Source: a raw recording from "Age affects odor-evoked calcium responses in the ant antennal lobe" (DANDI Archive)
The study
The authors image odour-evoked calcium signals in the antennal lobe of living clonal raider ants (Ooceraea biroi) and ask whether odour coding differs between young, nurse-like workers (about two weeks old) and older, forager-like workers (about two months old). Ants received five general odorants, two alarm pheromones or paraffin oil solvent.

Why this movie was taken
It is one of many recordings in that collection, not selected for what it shows. A 16-day-old line B worker received 48% 3-hexanone, a general odorant, triggered from 2.4 to 7.4 s; arrival at the antenna is not marked. GCaMP6s reports calcium in Orco-positive olfactory sensory axons in the glomeruli. Right antennal lobe; up is lateral, right is anterior. Two-photon volumes, 1.21 s apart, 0 to 47.18 s, 0.385 µm per pixel. Top: mean of four planes 25-70 µm deep; bottom: mean of four planes 85-130 µm deep. Left: fluorescence, with separate contrast per row. Right: change from the first three volumes (dark grey none, brighter a rise, black a fall). Only 8 of 33 planes are used, aligned in x and y; depth motion and bleaching are uncorrected, so lobe-wide mottling or dimming may be artefact.

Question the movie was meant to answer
Does calcium in the sensory axons change around the odour pulse, and if so where, when and for how long?

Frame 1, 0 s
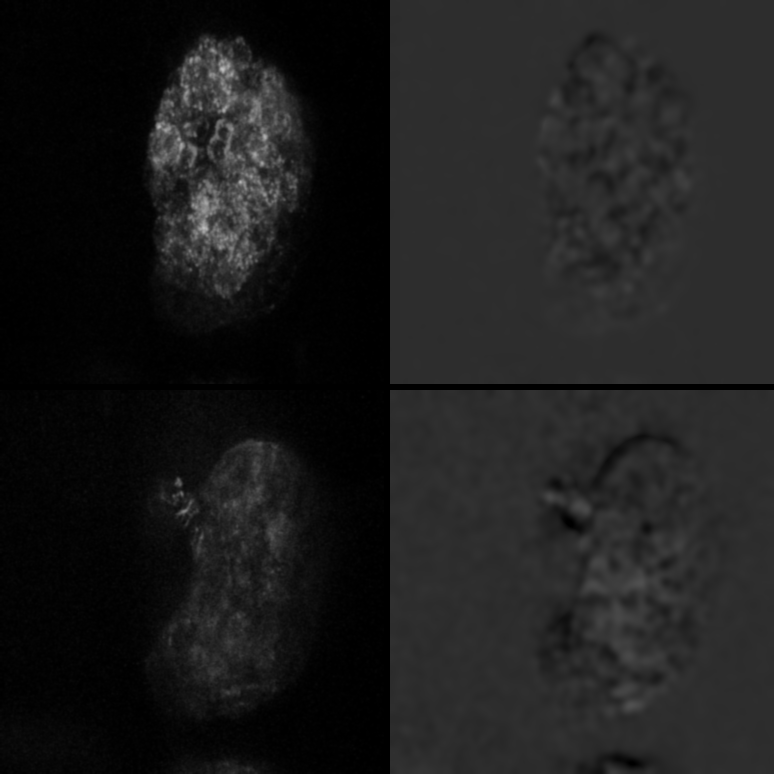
The axon terminals of Orco-positive olfactory sensory neurons are at rest here, before the odour is triggered, and their GCaMP6s glow shows where they end. These neurons have their cell bodies in the antenna. In insects generally, neurons expressing the same odorant receptor converge on one or a few glomeruli, where they synapse onto projection neurons and local interneurons. Ants have several hundred glomeruli, in keeping with their large receptor repertoire. When an odorant opens receptor-Orco channels, spikes reach the terminals and calcium enters, driving transmitter release and brightening GCaMP6s. The 3-hexanone pulse therefore tests which glomeruli this young worker recruits, and for how long.

In the shallower planes, the terminals pack into rounded, granular glomeruli, and a few near the lateral half form ring-like outlines, probably because axons ramify mainly around the glomerular rim. Deeper tissue is dimmer and more streaked, and a cluster of bright fibres on the posterior side may be sensory axon bundles.

No glomerulus stands out as active. The frame belongs to its own baseline, so the dark crescent on the deep lateral edge and the paired bright and dark patches at the fibres more likely reflect slight brain movement than calcium.

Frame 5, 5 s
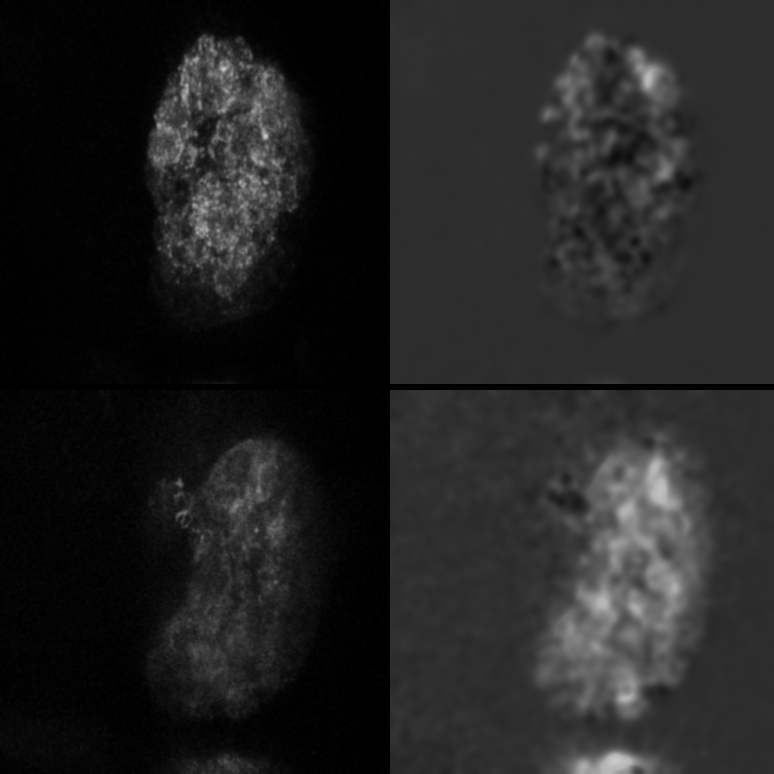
Odour-evoked calcium begins to enter the sensory axon terminals. After two volumes from trigger onset with no lobe-wide increase, fluorescence rises between 3.6 and 4.8 s, by about 35% in the deeper planes but only 6% in the shallower ones. The delay probably reflects odour travel to the antenna more than neural conduction, which is much faster than one volume.

In the deeper planes the rise covers most of the lobe, strongest in an anterolateral patch and weakest posterolaterally. In the shallower planes it is clearest in one glomerulus-sized patch at the anterolateral edge, perhaps the same or neighbouring glomeruli. Broad recruitment is plausible because a concentrated odorant can activate many receptors.

Depth motion explains this less well. The shallow ring-like outlines faded by 2 s, before the rise, and the anatomy has changed little since. This ant's propionic acid trial shows no rise at this moment, whereas its other 3-hexanone trial rises in the same volume. Tissue beyond the medial edge brightens too; it is probably the left antennal lobe, served by the other antenna. The posterior fibres show no clear increase, so the change is not uniform gain.

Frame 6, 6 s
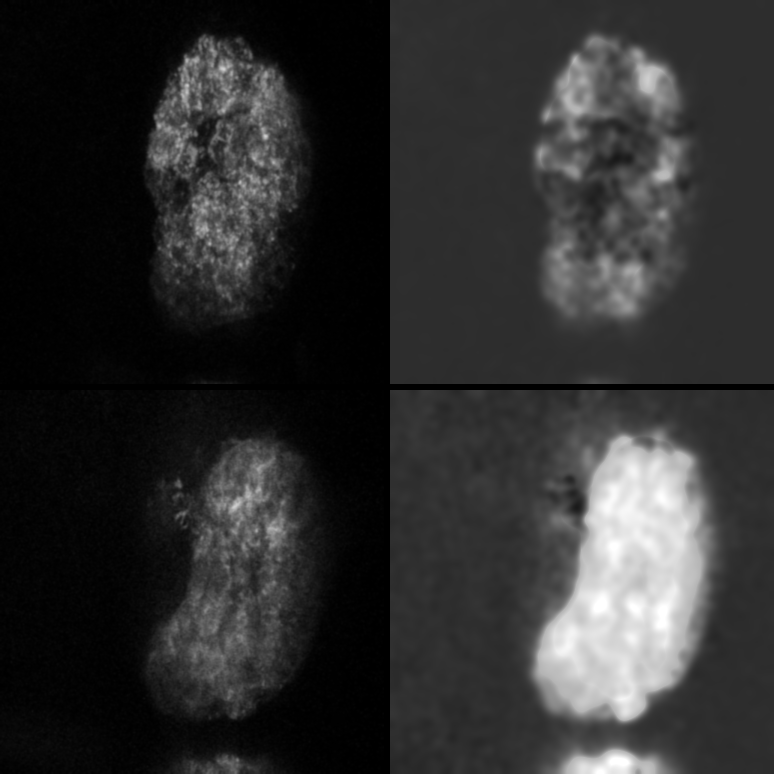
The sensory axon terminals take up calcium rapidly while the odour is still on, and the deeper glomeruli lead. Deep fluorescence reaches about 2.6 times rest in this volume, against about 1.25 times in the shallower planes. The deep rise fills the lobe to its boundary, as expected if many receptor types are recruited together by concentrated 3-hexanone.

A depth shift is unlikely to be the main cause. Shallow glomerular outlines match those of the previous volume as closely as in quiet periods, and the deep streaks keep their places while brightening. The ant's other 3-hexanone trial gives the same early, deep-first rise, whereas propionic acid, imaged in the same ant, gives none. Some small displacement cannot be excluded.

In the shallower planes the anterolateral patch is about twice its resting level, and the medial and posteromedial parts now join it. Most of the small central lows left by the earlier shift near 2 s fill in, but the centre itself hardly rises. The posterior fibres stay near their resting brightness, so calcium is not yet visible there.

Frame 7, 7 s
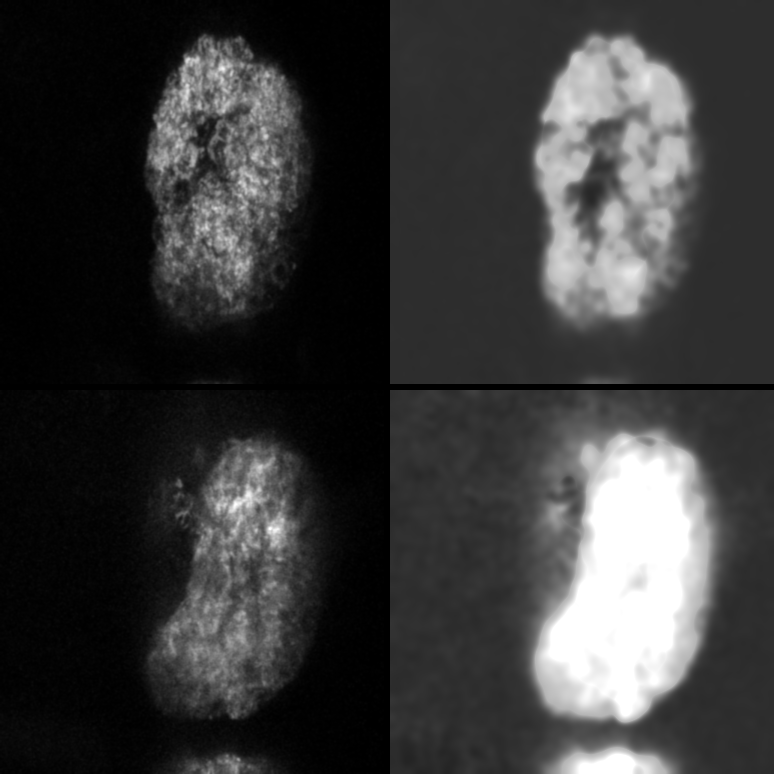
The sensory axon terminals keep gaining calcium across most of the lobe while the odour is still on. Fluorescence now stands at about 3.7 times rest in the deeper planes and 1.8 times in the shallower ones, where the response is accelerating. The central gap and the ring-like glomerulus beside it keep nearly the same form as at 6 s while the lateral, posterior and anteromedial parts brighten around them. The deep lobe brightens with its streaks unchanged, and the posterior fibres barely follow.

Such breadth fits concentrated 3-hexanone opening many receptor types, with calcium building under sustained firing and slow GCaMP6s decay. The shallower glomeruli lag the deeper ones by about a volume; their receptors may be less sensitive to this odorant, so that they need more of it to respond.

The centre of the shallow planes has not fallen: it stays near its resting level, partly because the tissue gap holds few axons, so it gives no sign of inhibition. A faint ring newly visible at the anteromedial edge could be either recruitment or residual movement.

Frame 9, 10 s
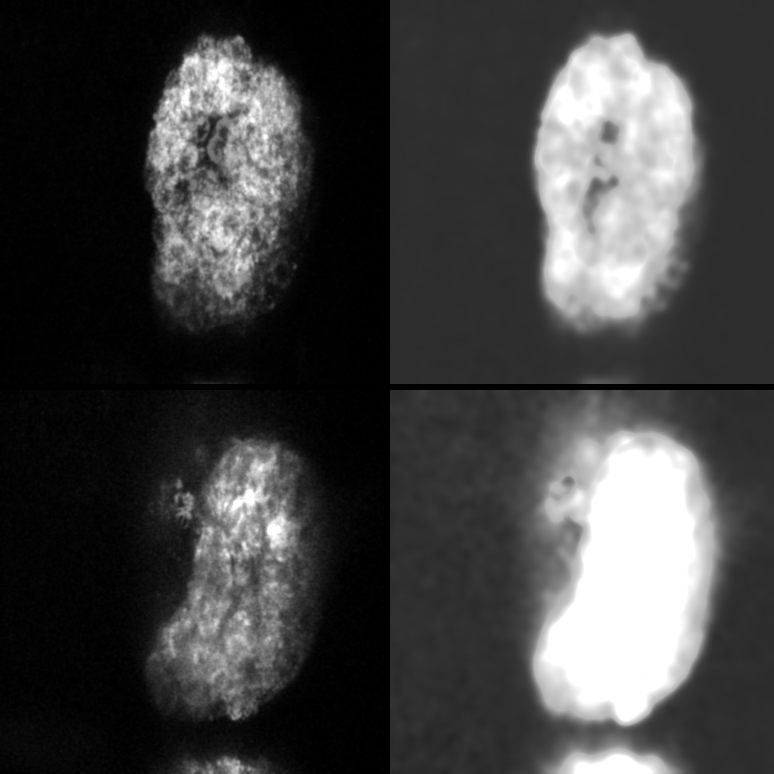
The sensory axon terminals keep gaining calcium after the trigger ends at 7.4 s, so the response outlasts the pulse command. In the shallower planes the steep step comes by 8.5 s, followed by a smaller rise by 9.7 s, to about 2.7 times rest: a slowing climb, not yet decay. The lateral and medial ends gain more than the middle, so recruitment is uneven. The deeper planes reach about 4.8 times rest, brighter on average than the shallower tissue was before the odour, and an anterolateral glomerulus-sized spot stands out. Sliding resting shallow tissue into the deep planes could not make them this bright, so calcium is much the better explanation.

The late climb probably combines odour still reaching or leaving the antenna, continued receptor firing and slow GCaMP6s kinetics.

Part of the posterior fibre cluster, which had barely followed at 7 s, now brightens strongly beside fibres that change little. If these are sensory axon bundles, spikes are probably raising calcium along some of them, though movement may add to it. The unresponsive centre of the shallow planes shrinks as well.

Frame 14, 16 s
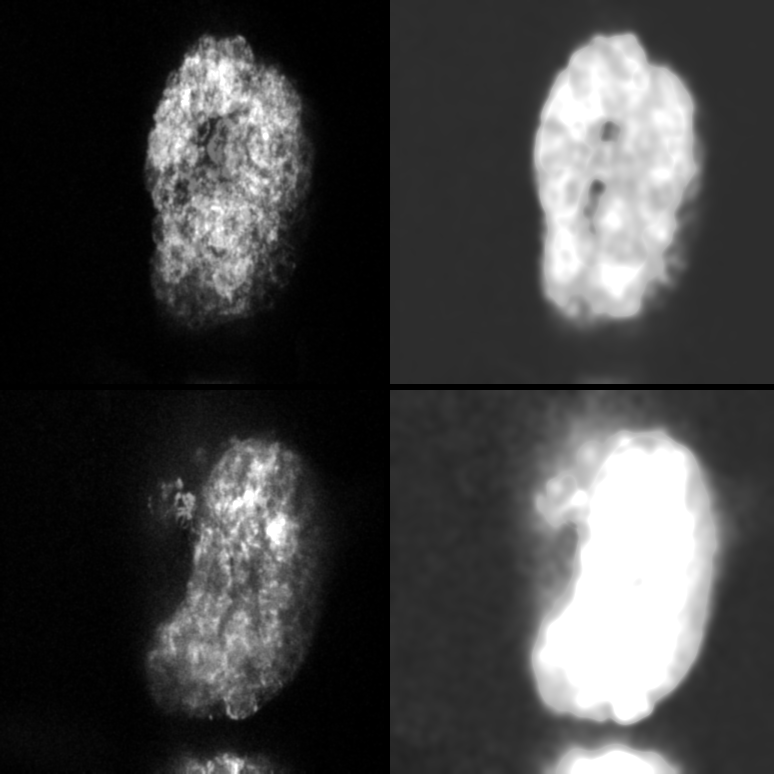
The sensory axon terminals reach their calcium peak and pass it. The shallower planes top out at about 2.8 times rest near 12 s and the deeper planes at about 5.1 times near 13 s, five to six seconds after the trigger ended. By 16 s each is only about 4% dimmer. The first clear loss is anterolateral, where the shallow response began, while the posterolateral part is still near its peak.

GCaMP6s lingers for seconds after spiking, but so late a peak probably also needs odour remaining around the antenna or continued receptor firing. In Drosophila, sensory axons in some glomeruli also show calcium responses that outlast the odour (PMC5960692).

The brain drifts slowly at the same time: the ring-like glomerulus beside the central gap fills into a disc, as if the planes were sliding from its hollow middle toward its axon-rich cap. That drift can alter the local pattern, but the plateau follows the same smooth course at both depths, so calcium probably dominates. The posterior fibres that lit up at 10 s stay bright in place, while others begin to appear beside them, probably through the drift.

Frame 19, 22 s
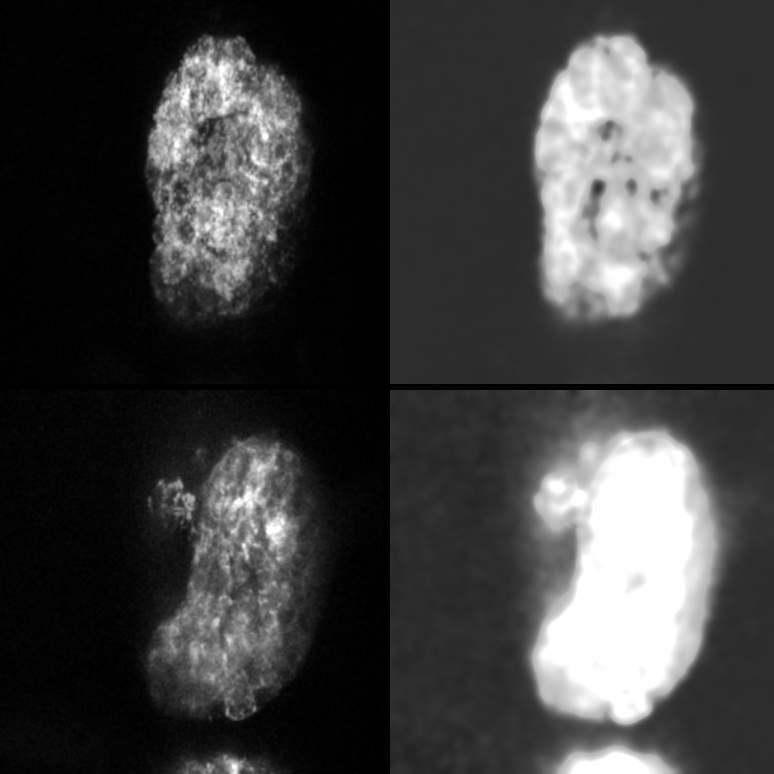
The sensory axon terminals are recovering slowly, with calcium still well raised about 15 s after the trigger ended. The deeper planes have come down from about 5.1 to 4.3 times rest and the shallower from 2.8 to 2.4, so each has lost roughly a fifth of its rise. The shallow loss is greatest in the anterior half and medially. The deep anterolateral spot dims too, to about 4.8 times rest. Calcium clearance should dim GCaMP6s gradually, but this decline is slow enough that lingering odour or continued receptor firing is probably sustaining the signal.

Depth drift continues and shapes local detail: the ring-like glomerulus loses its distinct outline and more fibres enter the posterior cluster. The faint glow beyond the shallow lobe's medial edge fades back to its resting level after rising with the odour, so it probably belongs to a response in the left antennal lobe rather than to drift.

Small spots in the central and anteromedial lobe have lost their rise but do not fall below rest, so they are no evidence for inhibition.

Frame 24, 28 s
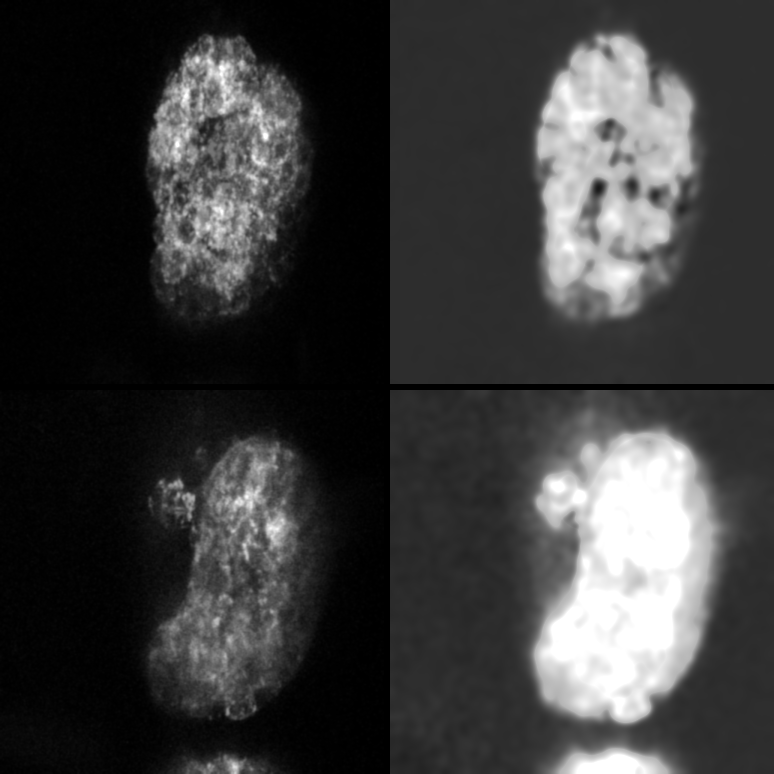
The sensory axon terminals continue a slow recovery about 20 s after the trigger ended. Deep fluorescence falls from about 4.3 to 3.6 times rest, and the change there, until now mostly off scale, breaks into patches. The anterolateral spot loses about a quarter of its remaining rise, to 3.9 times rest, while staying among the brightest sites. Glomerular outlines hardly move in either set of planes, so depth drift explains this fading less well than falling calcium does.

Bleaching is a minor factor: in this ant's propionic acid trial, fluorescence in the deeper planes dropped by only about a tenth over a whole recording. The brightest posterior fibres also dim only slightly here, while the deep lobe falls clearly.

The spots of weak response in the shallower planes widen in place, and another opens at the anterolateral margin. Almost none lies below rest yet, so most are glomeruli or gaps losing their rise rather than inhibited terminals. Posterolateral and medial patches remain raised, perhaps through lingering odour or receptor firing, though a baseline taken at a slightly different depth makes full recovery hard to judge locally.

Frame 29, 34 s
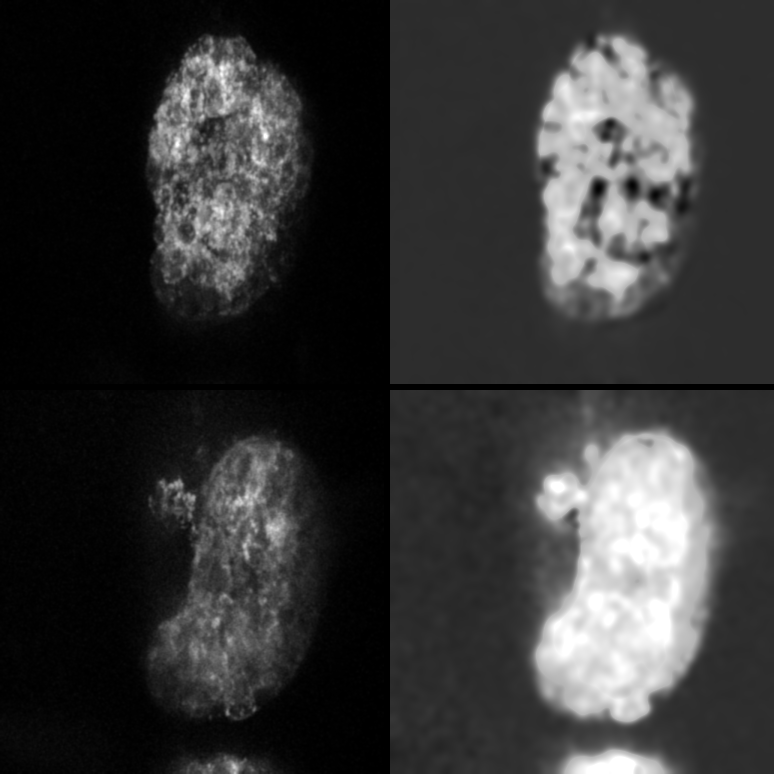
The sensory axon terminals keep clearing calcium slowly, more than 26 s after the trigger ended, without returning to baseline. The deeper planes have now lost about half of their peak rise, down to about 2.9 times rest, and the shallower planes likewise, at about 1.8 times. The almost continuous deep rise thins smoothly, volume by volume, into glomerulus-sized patches, and the anterolateral spot dims to about 3 times rest. Glomerular outlines barely move and there is no sudden step, so a large depth shift is unlikely. GCaMP6s decay alone should be faster than this, so lingering odour or receptor firing may be sustaining the signal.

The posterior fibres now dim together with the lobe, and so does the tissue beyond the deep medial edge. That tissue was already faintly in view at rest and rose with the odour, so its fading fits recovery of a response, probably in the left antennal lobe, better than movement or bleaching.

In the shallower planes a few small spots drop below rest for the first time, some at the lateral tip and posterior margin. Fading calcium over a slightly mismatched baseline explains them better than inhibition starting so late.

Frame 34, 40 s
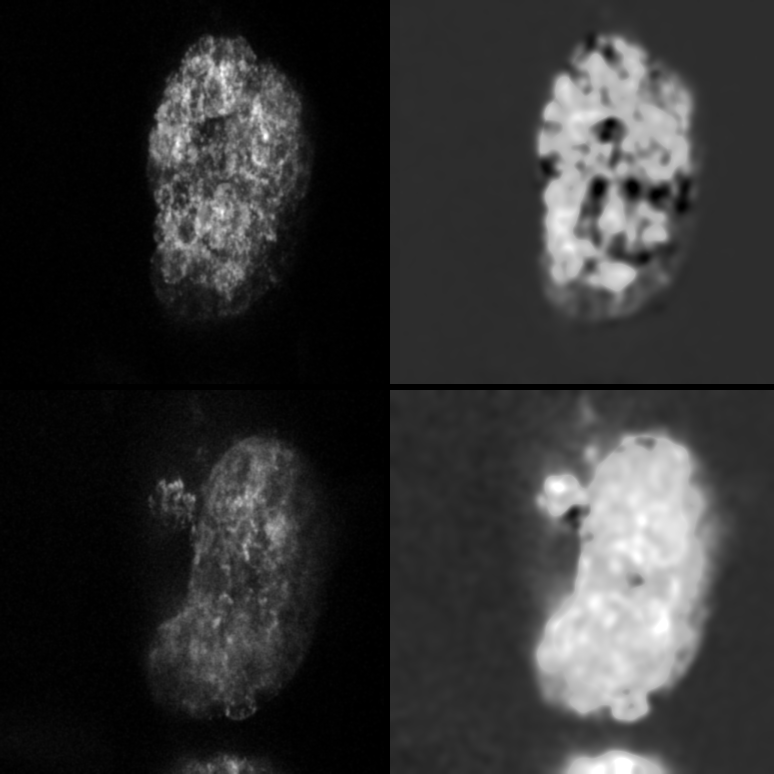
The sensory axon terminals keep losing signal slowly, still without reaching baseline about 33 s after the trigger ended. The deep rise fades smoothly from volume to volume, from about 2.9 to 2.4 times rest, leaving its strongest remnants in glomerulus-sized patches in the central and medial lobe, and the anterolateral spot dims again in raw fluorescence. In the shallower planes the decline is slighter and patchier, to about 1.7 times rest, and posteromedial and lateral patches stay raised.

Calcium clearance probably explains most of the deep fall. The posterior fibres and the tissue beyond the deep medial edge dim over the same seconds, as expected if they too are recovering; the ant's propionic acid trial shows too little overall dimming for bleaching to account for it. Glomerular outlines hold still, so any drift is small.

A weak spot emerges in the middle of the deep lobe, but it remains well above rest, so this tissue is recovering sooner than its neighbours rather than being inhibited. The gap beside the posterior fibres does fall below rest. As it held bright fibres at the start that have since moved out of view, displacement explains it well.

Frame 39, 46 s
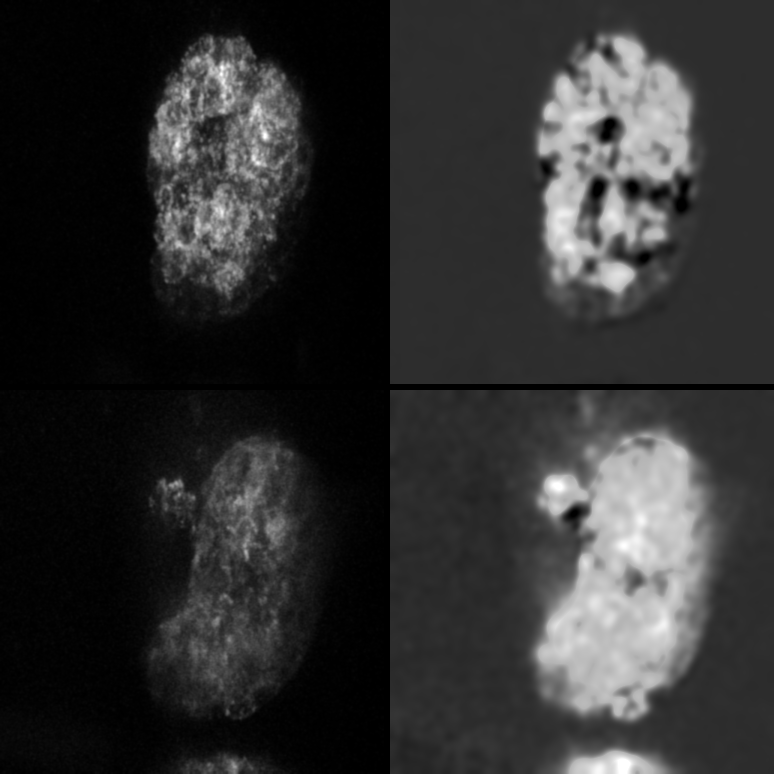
The sensory axon terminals still show no return to baseline about 39 s after the trigger ended, and the two depths now diverge. In the deeper planes signal keeps fading smoothly to about 2.1 times rest, roughly a quarter of the peak rise. The central weak spot widens and a second opens beside it, though both stay above rest; the posteromedial corner and the tissue beyond the medial edge dim too. The brightest posterior fibres are back near their resting brightness, although different fibres now lie in view.

In the shallower planes the overall level has stopped falling at about 1.7 times rest. The anterolateral part gains signal over several volumes as its small low spots fill in, while ring-like glomeruli in the posteromedial part lose definition. Neither uniform bleaching nor calcium clearance would brighten one region, so slow depth drift or tilt probably contributes. Late activity in those axons is possible but less likely, so long after the pulse; the ant's other 3-hexanone trial shows no late shallow gain.

The deep time course therefore remains the better guide to recovery; the shallow plateau may not be calcium.

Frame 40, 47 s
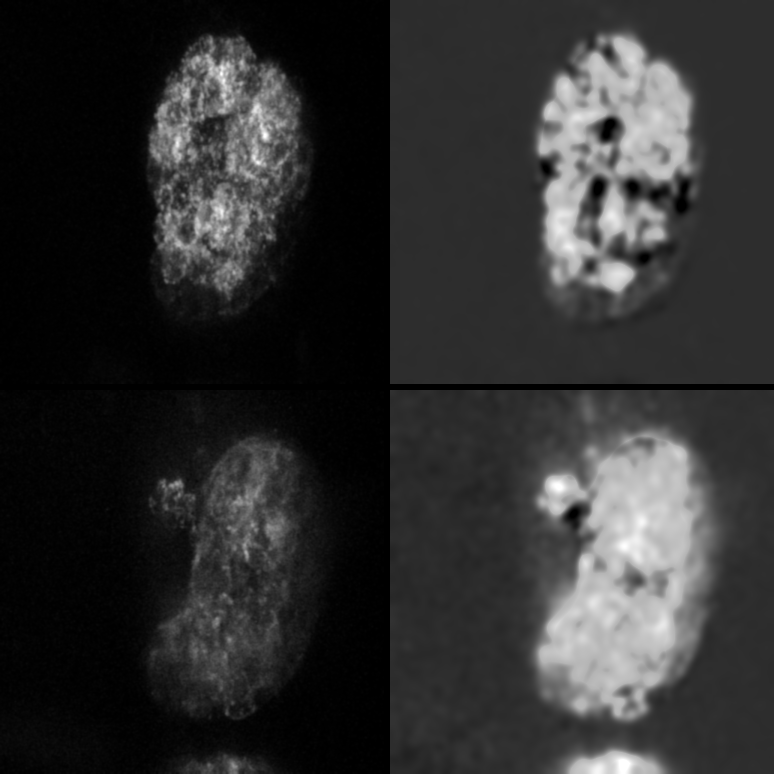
The sensory axon terminals end the recording without returning to baseline, about 40 s after the trigger ended. The deeper planes stand at about twice their resting level, with roughly a quarter of the peak rise left, and the anterolateral spot is at about 1.8 times. In this single volume the deep loss continues: the rise thins slightly at the lateral tip, along the posterior margin and in the medial half, while the central weak spots stay in place. The shallow pattern is almost unchanged at about 1.7 times rest, with the anterolateral gain creeping up a little further.

With glomerular outlines still, the deep losses fit continuing calcium clearance, with a little bleaching or drift. The brightest posterior fibres have come back to their resting brightness. The tissue beyond the deep medial edge is still raised, at about a third of its peak rise, much as the lobe is, which fits a parallel, unfinished recovery in the left antennal lobe. The anatomy in view differs from that at the start, so some of the remaining elevation, especially in the shallower planes, may be mismatch rather than lasting activity.

